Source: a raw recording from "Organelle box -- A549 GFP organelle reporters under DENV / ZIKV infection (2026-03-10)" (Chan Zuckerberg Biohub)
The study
Live A549 human lung adenocarcinoma cells, each well carrying one GFP-tagged organelle marker, were imaged in 3D every 6 h on a spinning-disk confocal under dengue virus, Zika virus or uninfected conditions (two uninfected wells).

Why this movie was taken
It is one field of many in a survey of organelle reporters under infection, and was not chosen for what it shows. This field is from dengue well C1. Left panel: GFP-tagged NPM1, a nucleolus marker, as a maximum projection that may not span the full cell depth, shown reduced in size with gamma 0.7 and fixed contrast; the brightest parts can saturate. Right panel: label-free phase of the same field, one plane, reconstructed from brightfield. Scale 0.353 µm per pixel. There are only 4 frames, at 0, 6, 12 and 18 h after the first; filming began a few hours after virus was added, exact delay and dose not given. No channel reports which cells are infected. Cells can move, divide or detach unseen between frames. Bleaching, drift and focus are uncorrected. Fields of one well may overlap and are not independent replicates.

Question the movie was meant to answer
Do the NPM1-GFP signal, the nuclei or the shape and number of cells change over 18 h in a dengue-exposed well, and if so how, compared with Zika and uninfected wells?

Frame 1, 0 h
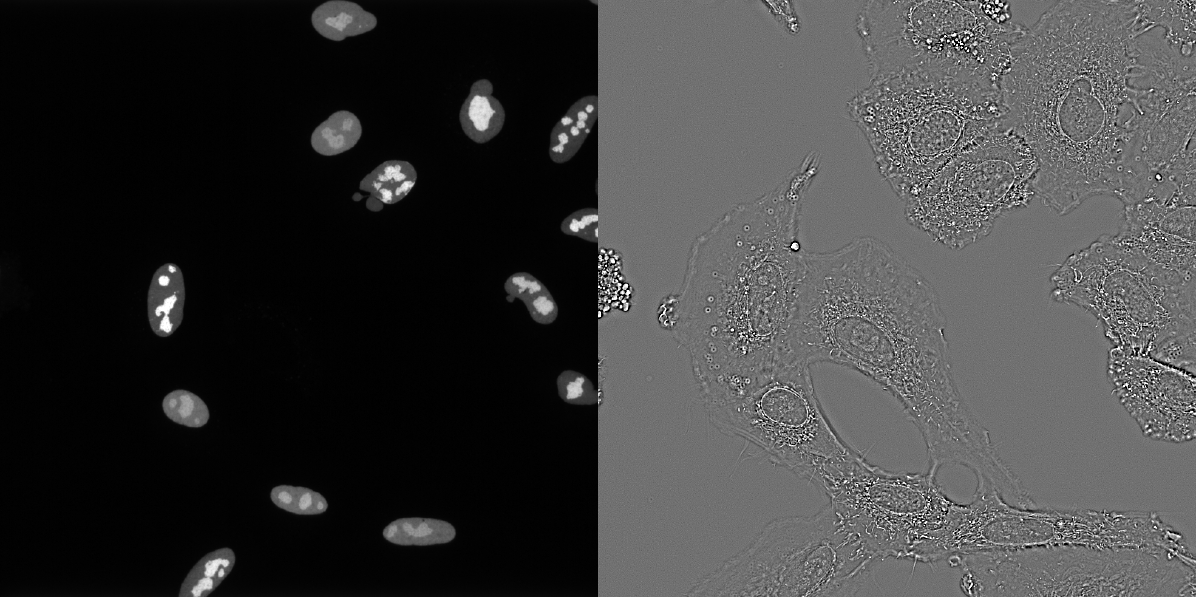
These A549 lung carcinoma cells are building ribosomes in their nucleoli, which NPM1-GFP marks. NPM1 is a scaffold of the outer, granular nucleolar layer, where it condenses with ribosomal RNA and proteins while exchanging with a nucleoplasmic pool. In other work, blocking rRNA synthesis rounds nucleoli and often releases NPM1 into the nucleoplasm. Dengue copies its RNA on ER membranes in the cytoplasm, but its capsid protein can reach nucleoli (PMC11326614), so the experiment asks whether exposure alters them or the cells.

Thirteen labelled nuclei are in interphase, most with several irregular, lobed nucleoli, suggesting continuing ribosome production. One well-spread cell has an ordinary nucleus in the phase image but no NPM1-GFP, so the reporter undercounts cells. NPM1 is divided unevenly: eight nuclei have intense nucleoli, about five to eight times their dim nucleoplasm, whereas five have weak nucleoli only about twice a brighter one. That inverse pattern hints at different partitioning rather than expression level alone. Uninfected wells contain both kinds, so virus is not needed to explain it; clonal differences could. Several nuclei bulge into blebs without nucleoli, and one has small detached or thinly tethered bodies, probably micronuclei. Weak lamina or chromosome missegregation, common in cancer cells, could explain these as readily as virus.

The cells remain spread and attached, with open substrate between groups; one contains many vesicles, and a granular, rounded cluster may be a dying cell. Nothing here identifies infected cells.

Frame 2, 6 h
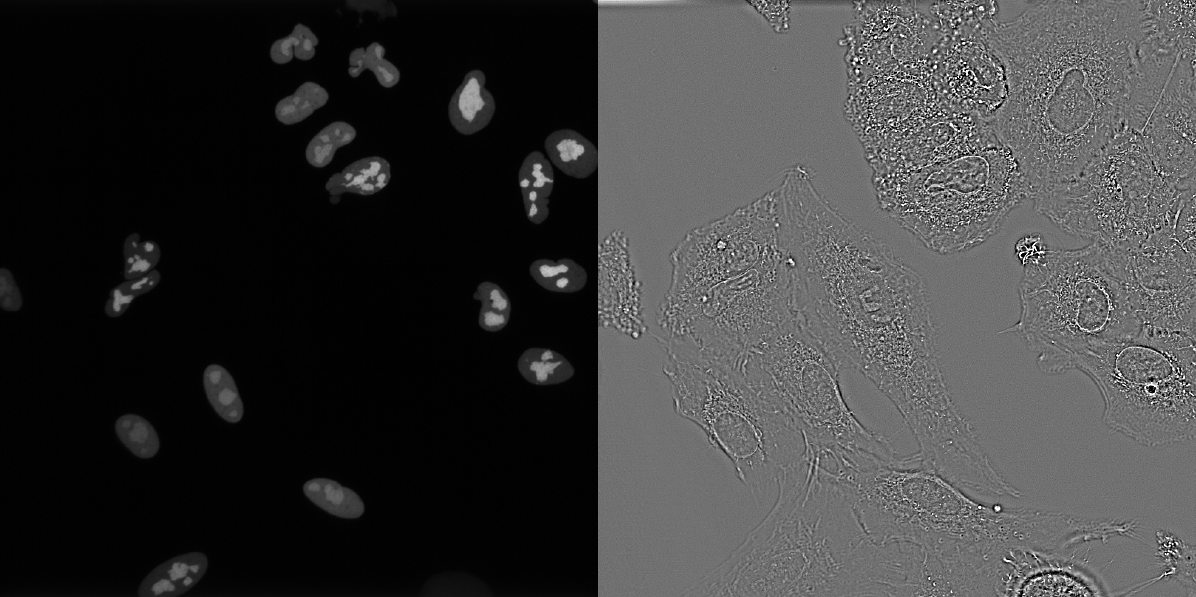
The cells are still cycling and keeping their nucleoli, so exposure has not shut this population down. At the lower edge one cell has rounded up on retraction fibres, with only faint, diffuse NPM1 and no nucleoli. This is probably mitosis, when rRNA synthesis stops and NPM1 disperses; uninfected cells round up with the same diffuse NPM1. Two smooth, weakly labelled nuclei near the top have become four smaller ones, probably through unseen divisions that passed on the evenly spread NPM1 pattern, though migration could contribute. All four are bent or lobed and two are split into three lobes, so nuclear shape changed about when these cells divided; uneven nuclear reassembly is one possible cause. The strongly labelled nucleus in the vesicle-rich cell has given way to two misshapen, adjacent nuclear bodies, suggesting faulty division or deep lobing; the vesicles have largely cleared.

Interphase nucleoli remain irregular rather than rounding. NPM1 looks dimmer everywhere, but nucleoli and nucleoplasm fade together, so the partition between them is kept and NPM1 has not been released. The loss is about one third on one side of the field and two thirds on the other, and another field of this well fades the same way now, so uneven light collection fits better than biology. Blebs persist but remodel, and one nucleolus now reaches into the neck of its bleb. A dim nucleus now lies where I suggested a dying cell, which weakens that reading.

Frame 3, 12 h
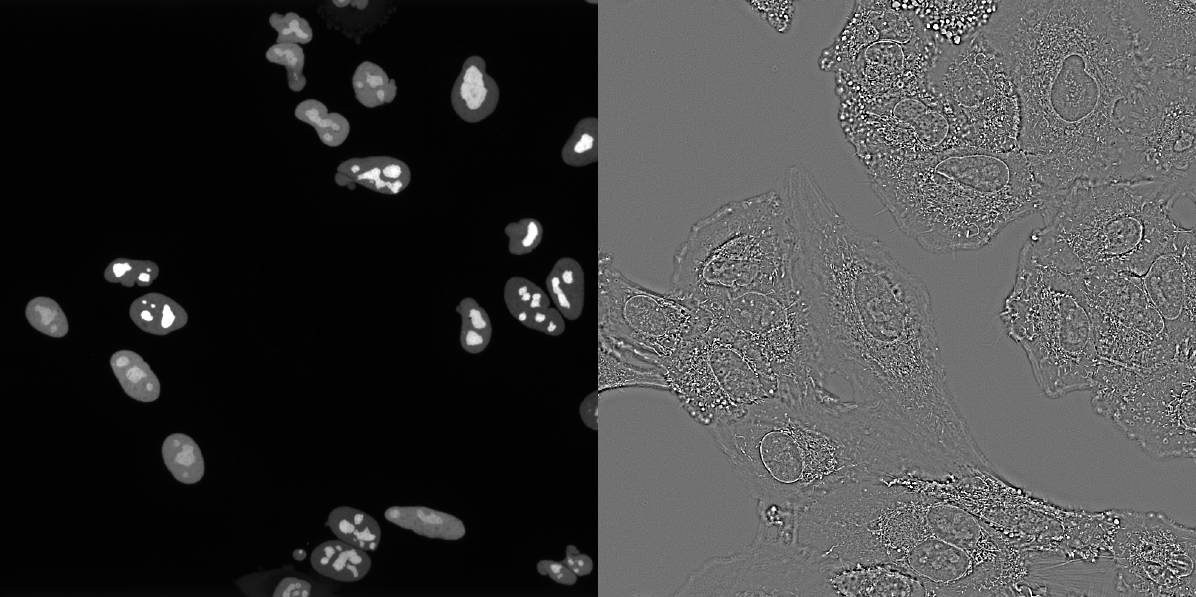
The cells keep dividing and making nucleoli, with no sign of the field shutting down. The rounded cell at the lower edge is gone, and two adjacent nuclei with several irregular nucleoli now lie some tens of micrometres from its former place. They may be its daughters, rebuilding nucleoli after mitosis, but both are already as large as other interphase nuclei and no cell border shows between them, so a binucleate cell that moved in fits as well; the strongly labelled nucleus seen nearby earlier is another possible source. Beside them, a compact cell at the edge carries NPM1 in its cytoplasm as well as in small nucleoli. In an uninfected well a pair of small cells with cytoplasmic NPM1 became ordinary nuclei within 6 h, so this cell has probably just left mitosis and is still re-importing NPM1. The two misshapen bodies are now separate nuclei, one smooth and one still notched, favouring two daughters over one deeply lobed nucleus.

NPM1-GFP has returned to about its starting level in nucleoplasm and nucleoli together, as expected if the 6 h dimming came from the light path rather than the cells. The separated pair's nucleoli look fewer and more compact, perhaps through fusion, but saturation hides detail.

Weakly partitioning nuclei still have irregular nucleoli in a bright nucleoplasm, consistent with a stable cell state. Lobed nuclei and a probable micronucleus persist without linking them to dengue.

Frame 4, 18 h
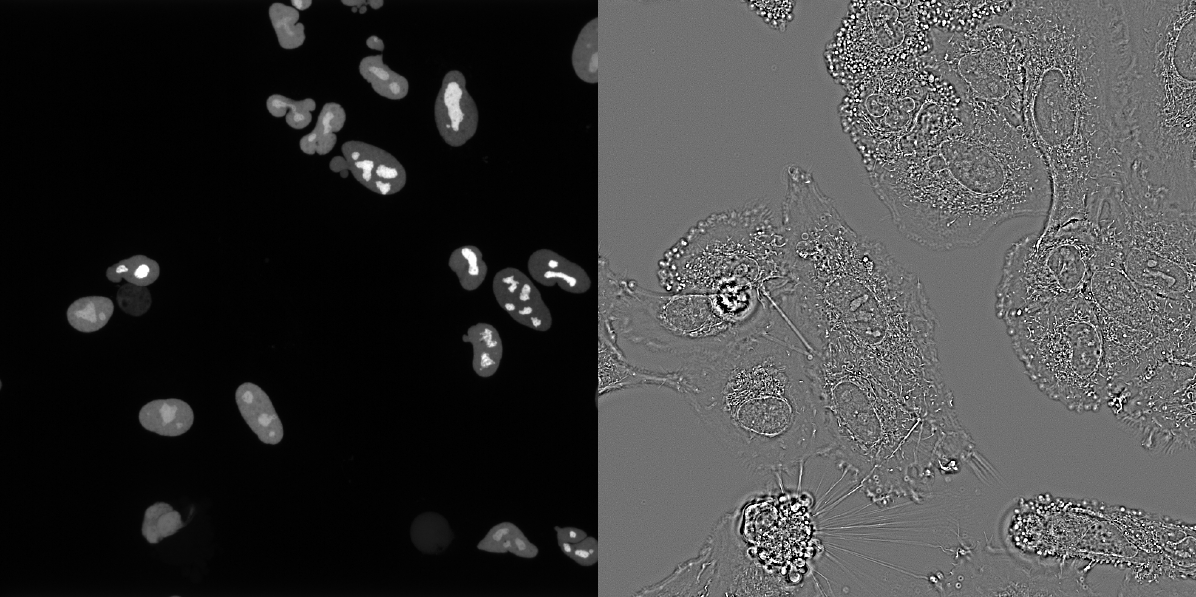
Some cells now appear to be dying, the first clear turn in this field. Near the lower edge, a cell has contracted onto retraction fibres and broken into blisters. Its NPM1 fills a compact, lobed nuclear body without nucleoli, with a faint trace in the blisters. Mitosis would usually spread NPM1 through a smoother rounded cell, so apoptosis fits better: caspases probably drove actomyosin blebbing while the nucleus condensed.

One strongly labelled nucleus of the separated pair is gone. Beside its probable surviving partner lies a small, refractile sphere holding faint NPM1 broken by dark, vacuole-like gaps, probably that cell's remains after its nucleoli dissolved. A smoother dim disc near the lower edge lies within the rounded, granular end of a cell group rather than in a refractile sphere, so it could equally be a rounded mitotic cell. The two adjacent nuclei there have detached, died or moved away.

Most remaining nuclei keep irregular nucleoli, arguing against general nucleolar collapse. Weakly labelled nuclei near the top are still lobed, as they have been since 6 h, and one has a small NPM1-containing body on a thin tether, probably a micronucleus or a nuclear bud. Similar blistered cells appear at 18 h in a Zika field and none is evident in two uninfected fields, but dengue is only one candidate: faulty division, imaging stress or ordinary turnover could also cause so few deaths.

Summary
These A549 cells assemble ribosomes in nucleoli, where NPM1 condenses with rRNA and proteins while exchanging with the nucleoplasm. At 0 h 13 labelled nuclei were in view, in interphase with mostly irregular, lobed nucleoli, a sign that ribosome production probably continued; at least one cell carried no visible reporter. At 6 h one rounded cell with diffuse NPM1 was probably in mitosis, and two weakly labelled nuclei had become four smaller, lobed ones. By 12 h about 22 labelled nuclei were visible, and a compact cell with cytoplasmic NPM1 had probably just divided. Unseen divisions probably explain much of that rise, although cells also crossed the field edges.

At 18 h about 19 labelled nuclei remained. One more cell had blistered and contracted onto retraction fibres around a compact nuclear body, most likely in apoptosis. Two faint discs lacked nucleoli. I read one, a small refractile sphere, as a dead cell; the other could be a rounded mitotic cell, and I cannot exclude mitosis for either. Most other cells stayed spread and kept their nucleoli.

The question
The movie answers this partly. Labelled nuclei rose from 0 to 12 h, then fell slightly at 18 h, when the clearest death appeared; two uninfected fields gained only a few nuclei over the same time, and one of them also dipped at 18 h, so the fall is not distinctive. Some nuclei were blebbed from the first frame, and clearly lobed ones became more frequent by 6 h and stayed so; uninfected fields hold such nuclei too. NPM1 brightness dipped at 6 h and recovered at 12 h, but nucleoli and nucleoplasm faded together, more on one side of the field, as in another field of this well, so this was imaging. Surviving interphase cells showed no general nucleolar rounding, loss or NPM1 release, though saturation could hide modest changes. Blistered cells also appeared in one Zika field at 18 h and in neither uninfected field I compared. Nothing can be attributed to dengue: infected cells are unmarked, no pre-exposure frame exists, and a few fields with so few deaths cannot decide it.

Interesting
1. Cells show two NPM1 patterns throughout: intense nucleoli in dim nucleoplasm, or weak nucleoli in brighter nucleoplasm. Uninfected and Zika wells show both, so virus is not required. Heritable differences in NPM1 partitioning or reporter expression could explain this. I am confident of the pattern, less so of inheritance. Frequent imaging to track lineages, raw-intensity ratios, FRAP and nascent-RNA labelling would test it.

2. Nuclear blebs mostly lack nucleoli, yet they contain NPM1 and remodel between frames. The constricted, weakly labelled nuclei cluster together and became lobed when their number doubled, so a shared lineage with weak lamina, or faulty reassembly after division, is possible. The shapes are clear; the cause is a guess. Lamin A/B1 staining, lamin rescue and counts over many matched uninfected fields would test it.

3. One strongly labelled nucleus at 0 h was replaced by two misshapen bodies at 6 h, which were separate at 12 h; one was gone at 18 h. Faulty division may have led to death. I have moderate confidence in the sequence, low confidence in the cause. Minute-scale imaging with chromatin, caspase and viral-antigen markers could separate mitotic error from infection.

